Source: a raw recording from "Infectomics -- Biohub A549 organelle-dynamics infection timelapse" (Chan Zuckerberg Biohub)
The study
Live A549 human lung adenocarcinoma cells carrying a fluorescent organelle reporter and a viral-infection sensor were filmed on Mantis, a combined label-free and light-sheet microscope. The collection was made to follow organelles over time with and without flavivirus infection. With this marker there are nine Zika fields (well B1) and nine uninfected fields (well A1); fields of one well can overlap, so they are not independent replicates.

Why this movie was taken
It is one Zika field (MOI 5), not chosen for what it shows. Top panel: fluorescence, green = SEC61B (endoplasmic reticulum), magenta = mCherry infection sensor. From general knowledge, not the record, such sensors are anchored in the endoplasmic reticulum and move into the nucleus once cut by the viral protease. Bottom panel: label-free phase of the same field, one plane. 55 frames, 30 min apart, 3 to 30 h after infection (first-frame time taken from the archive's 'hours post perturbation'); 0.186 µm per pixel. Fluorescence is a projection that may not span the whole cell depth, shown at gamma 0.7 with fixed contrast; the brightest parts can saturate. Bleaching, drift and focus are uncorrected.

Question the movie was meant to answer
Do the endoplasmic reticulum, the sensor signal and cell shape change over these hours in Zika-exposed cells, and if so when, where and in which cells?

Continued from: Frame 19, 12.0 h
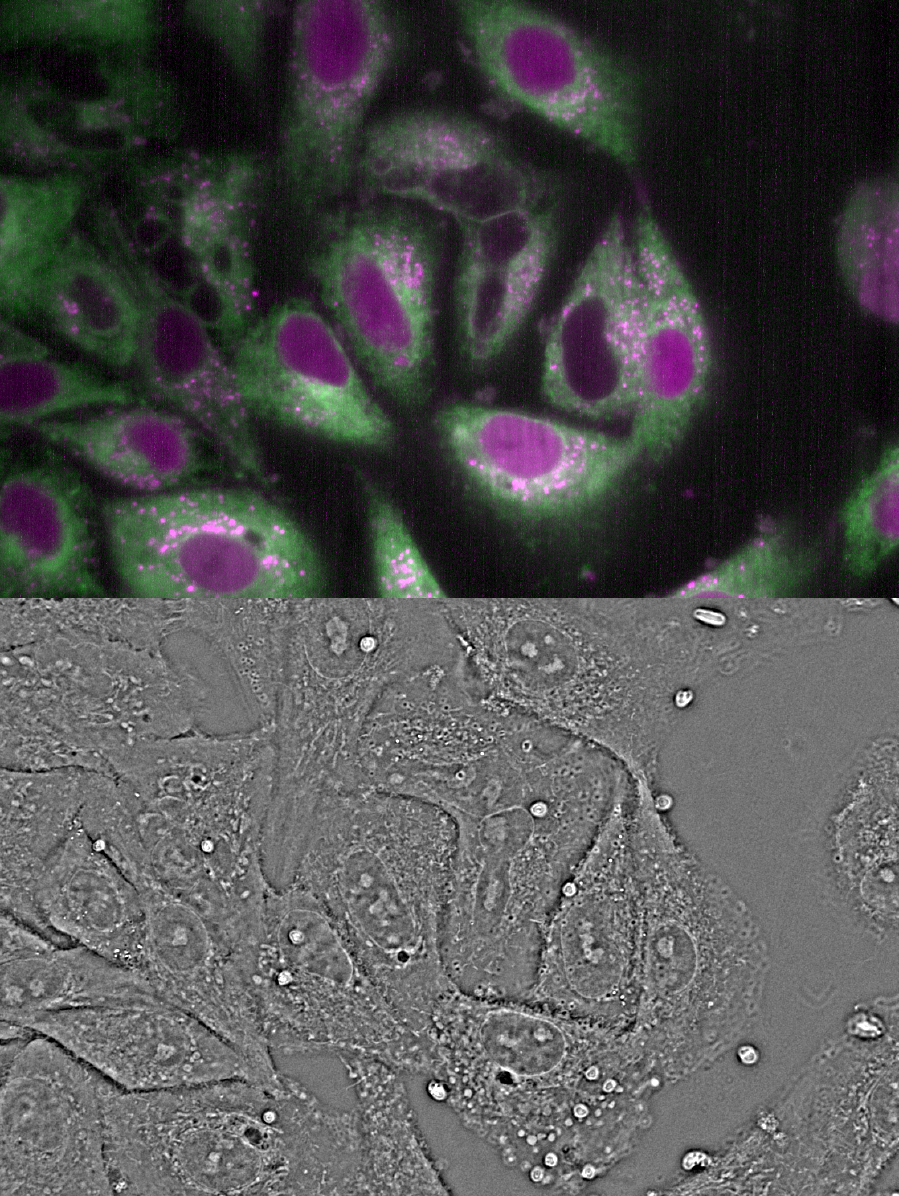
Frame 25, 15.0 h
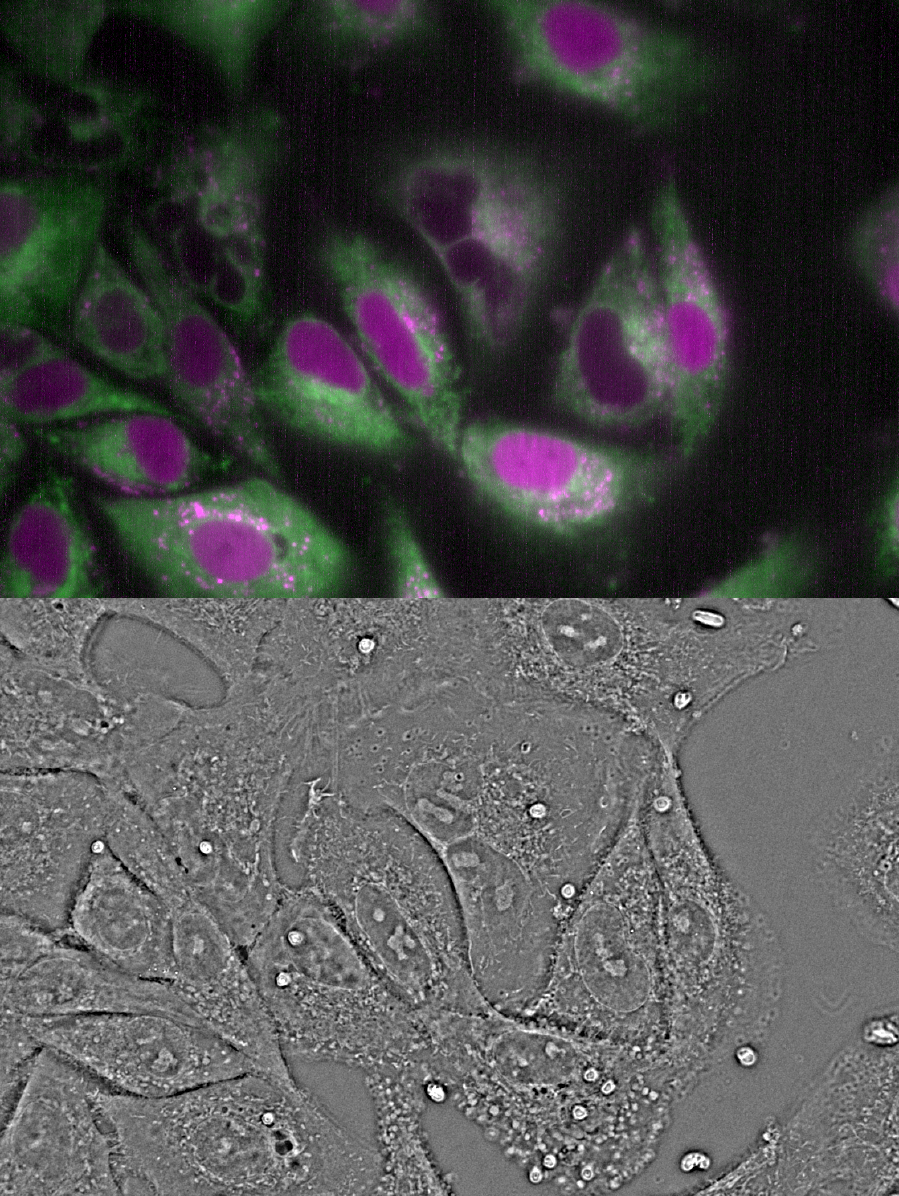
Nuclear mCherry keeps building in a subset of cells, as continued viral protease cleavage would predict. From 12 to 15 h it rises by about 40% in the brightest SEC61B cell and a quarter in the two central sisters, levels off in the touching pair's right partner, and stays low in the left partner. Unequal infection timing or sensor expression could explain this; slow virus-independent mCherry release is not excluded.

A spindle-shaped sensor-rich cell at lower left now shows the first distinct ER condensation. SEC61B gathers beside its nucleus through 12.5–15 h into a dense mass that flattens one side of it, while the cell stays attached. Viral ER remodelling or ordinary centrosomal crowding could look alike. The other sensor-rich cells show nuclear entry without such a compact mass.

The third division's daughters may have merged into one binucleate cell. By 13.5 h the lower compartments have rejoined into one notched nucleus, favouring lobes over separate micronuclei. The two nuclei now meet at a thin SEC61B-lined septum, beside one shared organelle-rich zone and within a common spread margin. "Touching again" at 12 h may therefore have been furrow regression, though tight overlap could hide a boundary.

The upper cell migrates out of the field, retracting its long tail by 13.5 h, normal motility rather than collapse.

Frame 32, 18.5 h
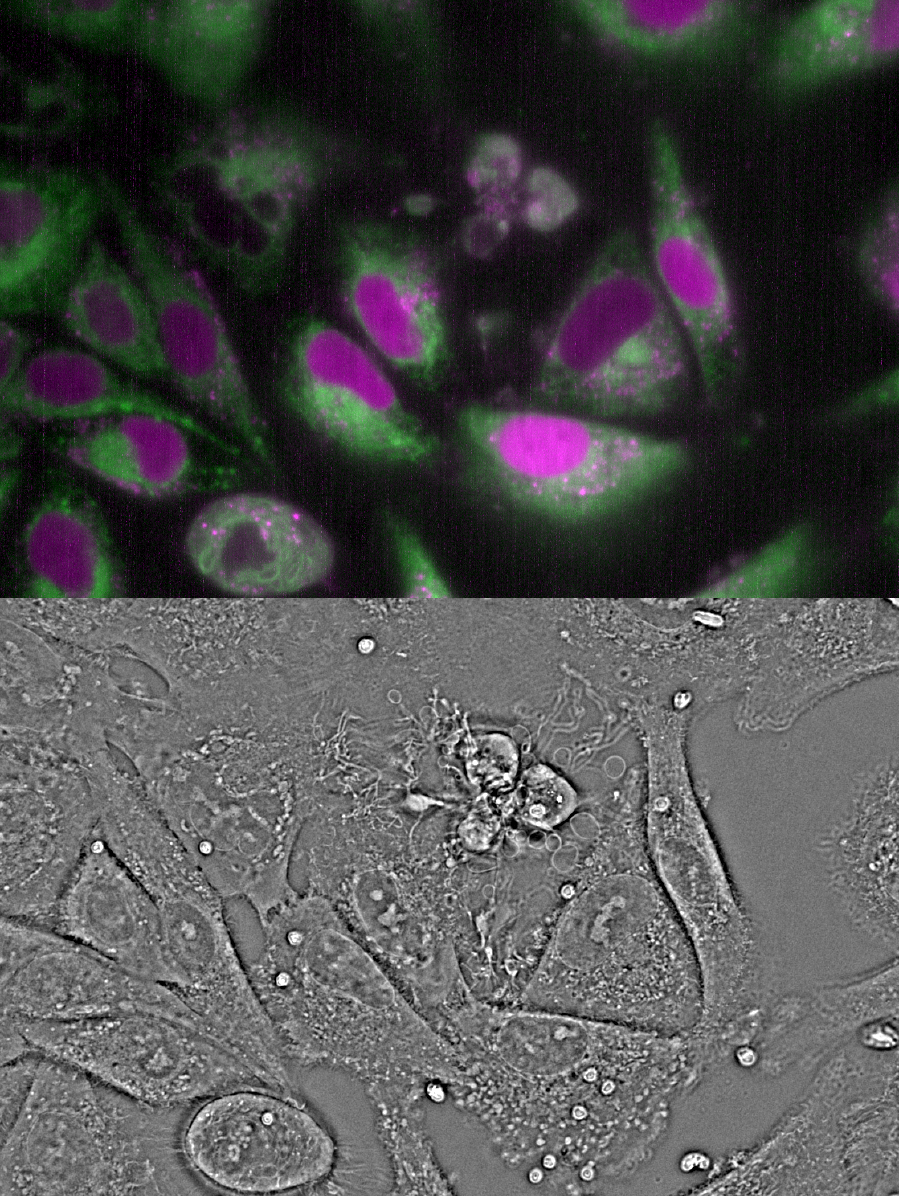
The binucleate cell has died, most likely by apoptosis. It was still spread at 15.5 h. By 16.0 h its lower margin had pulled away, both nuclei moving within one contracting body, which supports the merger. By 16.5 h it was a cluster of blebs, and it now lies in ER-filled fragments, the beaded strands of 17.5 h mostly gone. Its nuclei never became sensor-rich, so abnormal division explains the death at least as well as infection.

A large sensor-rich cell at lower left, below the spindle-shaped one, instead appears to be entering mitosis. At 17.5 h its nucleus lost mCherry as its cytoplasm gained a diffuse signal, fitting envelope breakdown releasing a soluble pool. It is now a smooth oval, with SEC61B-lined sheets curving around an irregular gap. Sensor entry therefore did not prevent rounding, though division is unproven.

The touching pair's left partner now gains nuclear mCherry, up by more than half since 15 h. From 15.5 h a dense SEC61B patch persists in its nuclear notch. The spindle-shaped cell keeps its ER mass, and denser ER also lies against the nucleus of the lower central sister. These are candidates for viral ER remodelling, although ordinary centrosomal crowding could look alike.

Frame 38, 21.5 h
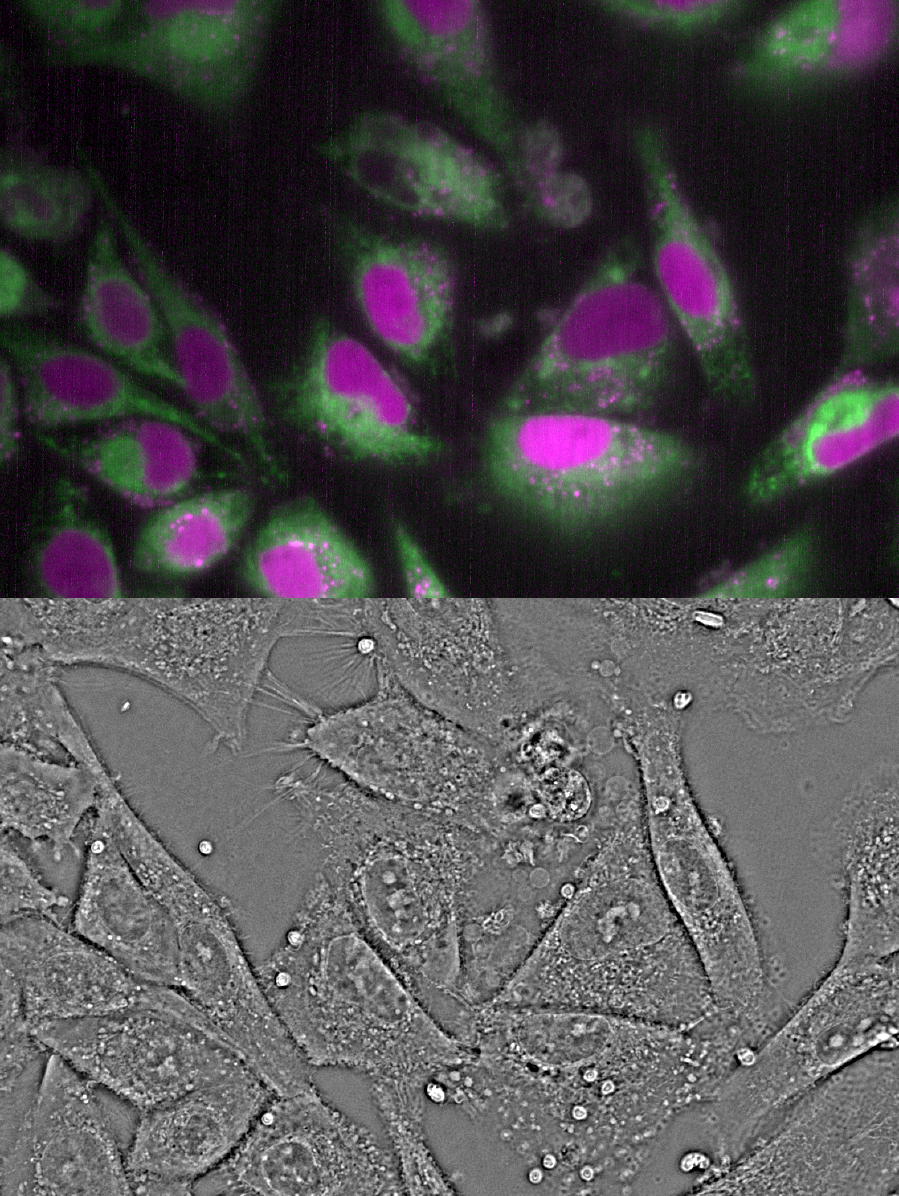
The large sensor-rich cell at lower left has divided, so neither infection, if its sensor reports it, nor nuclear mCherry entry blocked mitosis. Two daughters were present by 19.0 h and have since re-spread. Their reforming nuclei held little sensor at first, then filled progressively to 21.5 h, as expected if a soluble, already released mCherry pool is re-imported once envelopes close. This rise therefore need not mean new cleavage. A second sensor-positive cell, at the left edge, lost its nuclear signal by 20.0 h, rounded by 20.5 h and lay as two bodies by 21.0 h, so it too divided.

The dense SEC61B patch in the touching pair's left partner has dispersed by 21.0 h and its nucleus is smooth again, weakening remodelling there even as its nuclear sensor rises. Masses against two other nuclei persist. A sensor-rich cell entering at right has the strongest candidate yet, a bright ER mass curving its nucleus, but its history is unseen.

The sensor-poor, multilobed cell at upper left, a daughter of the 5.5 h division, contracts and migrates toward the fading apoptotic remains, leaving retraction fibres; it stays attached, so motility fits better than death.

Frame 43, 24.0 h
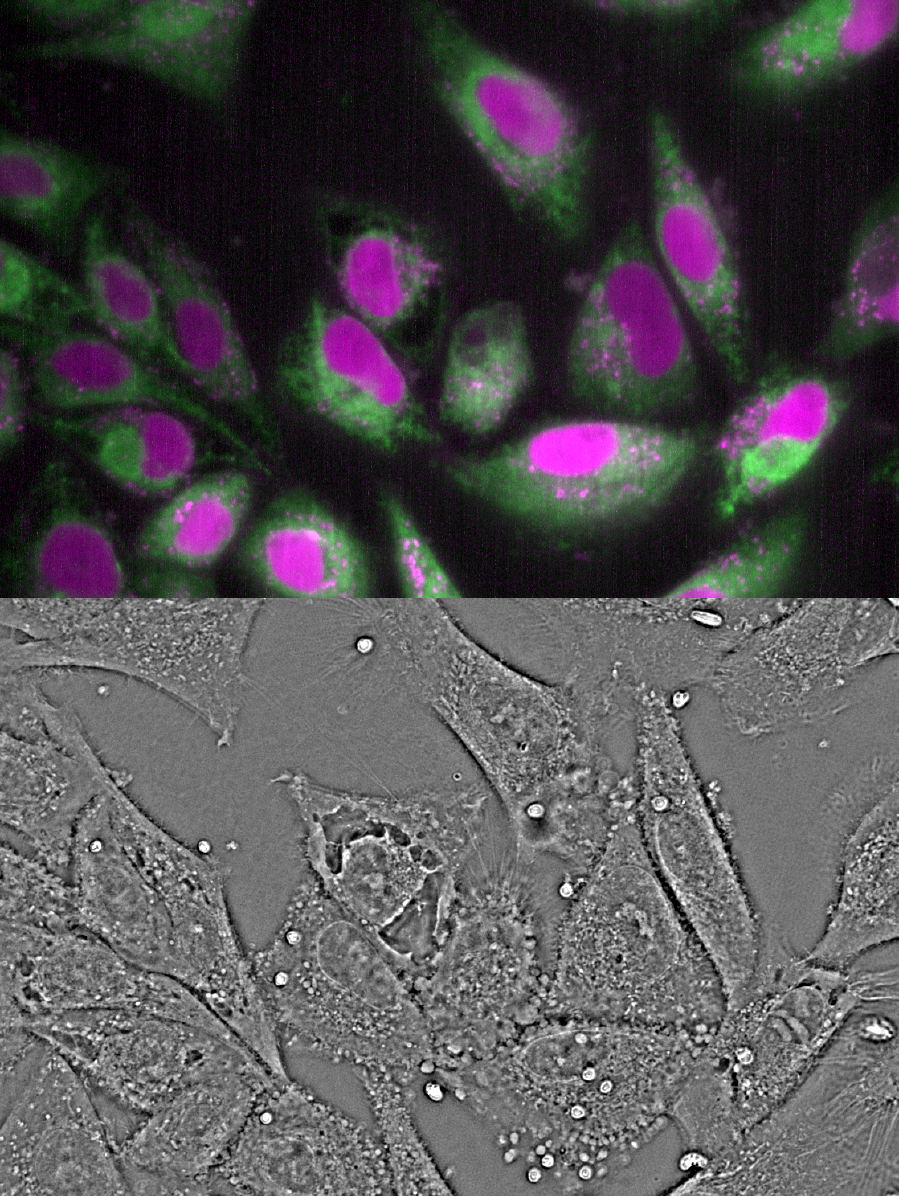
The upper of the two central sensor-rich sisters is now vacuolating, the first striking change in cytoplasmic structure in a cell with nuclear mCherry. Vacuoles appear beside its nucleus in phase at 22.0 h, then enlarge and probably fuse into an arc around it by 24.0 h. SEC61B is excluded from their interiors, yet the cell stays attached. Elsewhere Zika can cause ER-derived, paraptosis-like vacuoles (PMC6971992), but swollen endosomes or macropinosomes are equally possible, because the vacuole membranes are not resolved here. The lower sister, with its kidney-shaped nucleus, has none yet.

The right-hand cell's SEC61B mass persists and compacts from curved sheets into a rounded body pressed against the nucleus, strengthening the remodelling candidate. The spindle-shaped cell at lower left keeps a similar indenting mass. In other work Zika gathers ER into a replication compartment beside the nucleus (PMC13517270), though virus is unlabelled here.

The sensor-poor multilobed cell continues past the apoptotic remains, moving nearly 40 µm since 21.5 h and wedging between sensor-rich neighbours, so attraction to the debris is unlikely. A sensor-rich cell enters the vacated space as the remains fade.

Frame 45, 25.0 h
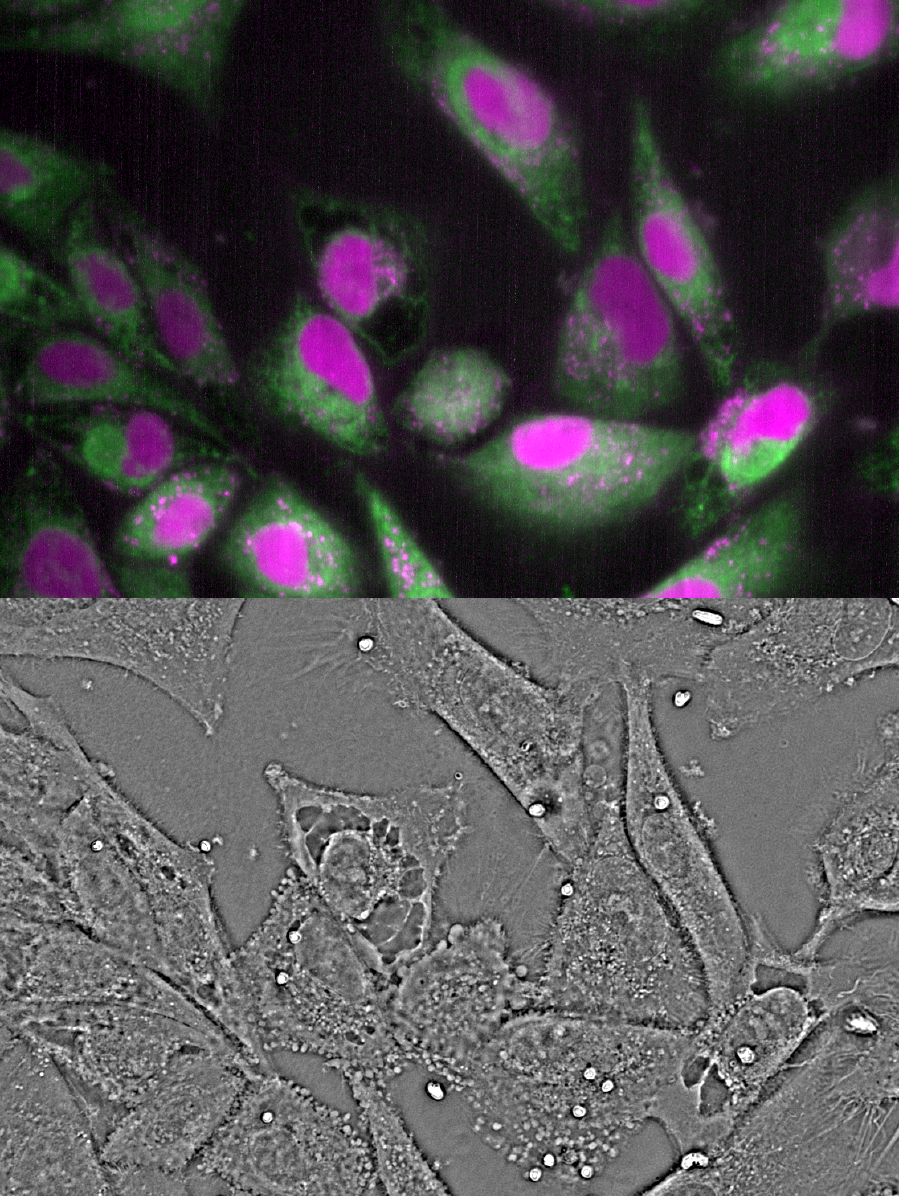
The right-hand cell, which held the strongest ER-remodelling candidate, is now vacuolating too. In phase, small clear vacuoles are already present at both ends of its body at 24.0 h and enlarge through 25.0 h, while the organelle-rich centre draws into a compact oval. SEC61B stays dense against the nucleus, but at the vacuolated end it thins to strands around dark holes. The spindle-shaped cell at lower left, which also carries an ER mass, shows a small clear vacuole beside its nucleus by 25.0 h. In both cells an ER mass preceded vacuolation, which suggests a sequence but does not show that one causes the other.

In the upper central sister, the vacuoles have expanded into chambers divided by thin septa. Fine SEC61B lines border them, which fits ER-derived vacuoles but also ER squeezed between swollen endosomes. The cell remains attached, with its nuclear mCherry retained.

The sensor-poor multilobed cell contracts into a rounded body with a scalloped edge, and its nuclear gaps disappear beneath diffuse SEC61B and sensor. Mitotic entry or early death is now possible, so my motility-only reading is less secure.

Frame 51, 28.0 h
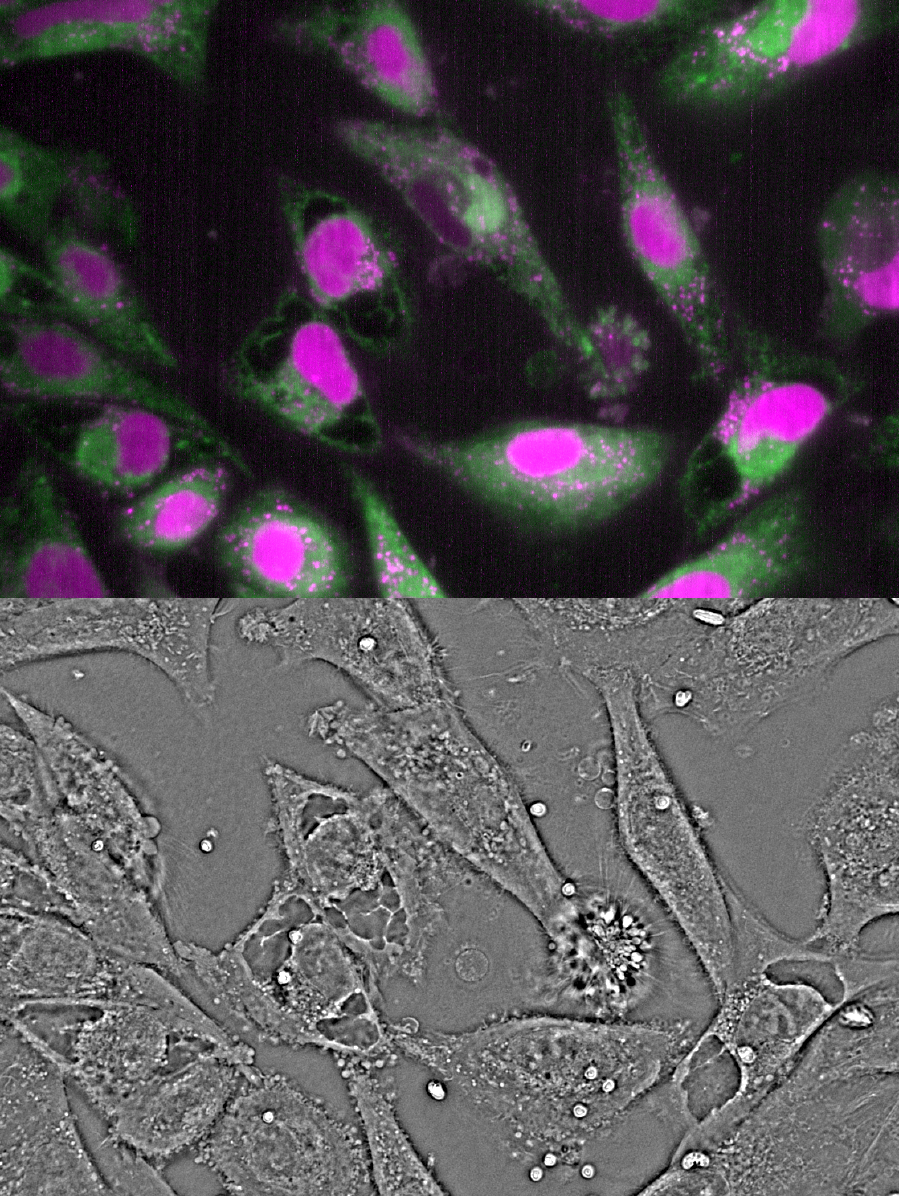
Two outcomes are separating among sensor-positive cells: vacuolation while still attached, and rapid death. The touching pair's left partner, the late sensor-gainer with a large, moderately filled nucleus, breaks into SEC61B-containing blebs between 25.0 and 25.5 h, then shrinks to a compact cluster by 28.0 h. This fits apoptosis, and no large vacuoles preceded it, so vacuolation is not a required step toward death. Its juxtanuclear ER patch had dispersed about four hours earlier, and its right partner, sensor-positive since about 9 h, stays spread and alive. How early or how much sensor enters the nucleus therefore does not by itself predict death. Zika-triggered death is plausible but unproven.

The lower central sister, with the kidney-shaped nucleus, vacuolates too, with small vacuoles opening by 25.5–26.0 h and flanking its nucleus by 28.0 h. In the right-hand cell, vacuoles enlarge into broad chambers rimmed by SEC61B, probably through fusion and fluid uptake. Both keep strong nuclear mCherry, so their nuclear envelopes probably still retain it.

The sensor-poor multilobed cell neither divided nor died: it elongated by 25.5 h, migrated back and re-spread, with a low-mCherry nucleus reappearing beside a dense ER patch. Its rounding was therefore reversible contraction, probably motility-related, although mitotic entry without division is not excluded.

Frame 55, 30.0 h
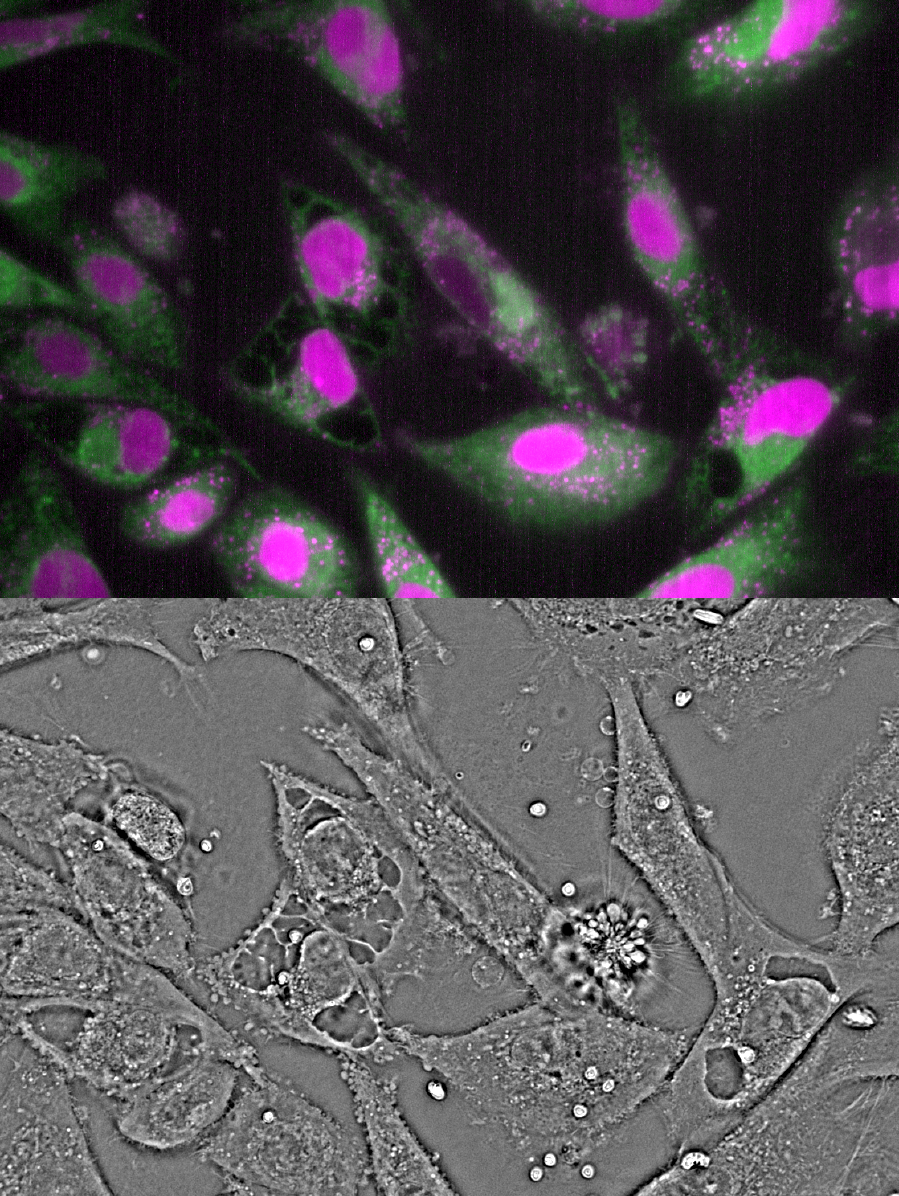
A cell at the upper left dies abruptly, while the vacuolated cells stay attached. It was spread at 27.5 h with a moderately sensor-positive nucleus, showed edge blebs and no resolved nucleus at 28.0 h, broke into blebs by 28.5 h and compacted to a granular body by 30.0 h. That fits apoptosis. Phase had shown only small clear slits in its cytoplasm at 25–27 h, never large chambers. Its nuclear sensor was modest, so infection is possible but not firmly assigned.

In the lower central sister, large vacuoles persist as chambers split by SEC61B-lined septa. The right-hand cell's lower vacuole instead shrinks from 28.5 h, so swelling is not one-way; fluid loss or membrane exchange may reverse it. Strong nuclear mCherry persists in both.

The multilobed cell narrows and migrates about 15 µm toward the older dead cell, still low in nuclear mCherry yet keeping its dense ER patch. Such masses are therefore not specific to sensor-rich cells. By 30 h, nuclear sensor is widespread and preceded vacuolation in the cells followed, but assigning virus as the cause in each cell needs a direct viral label.

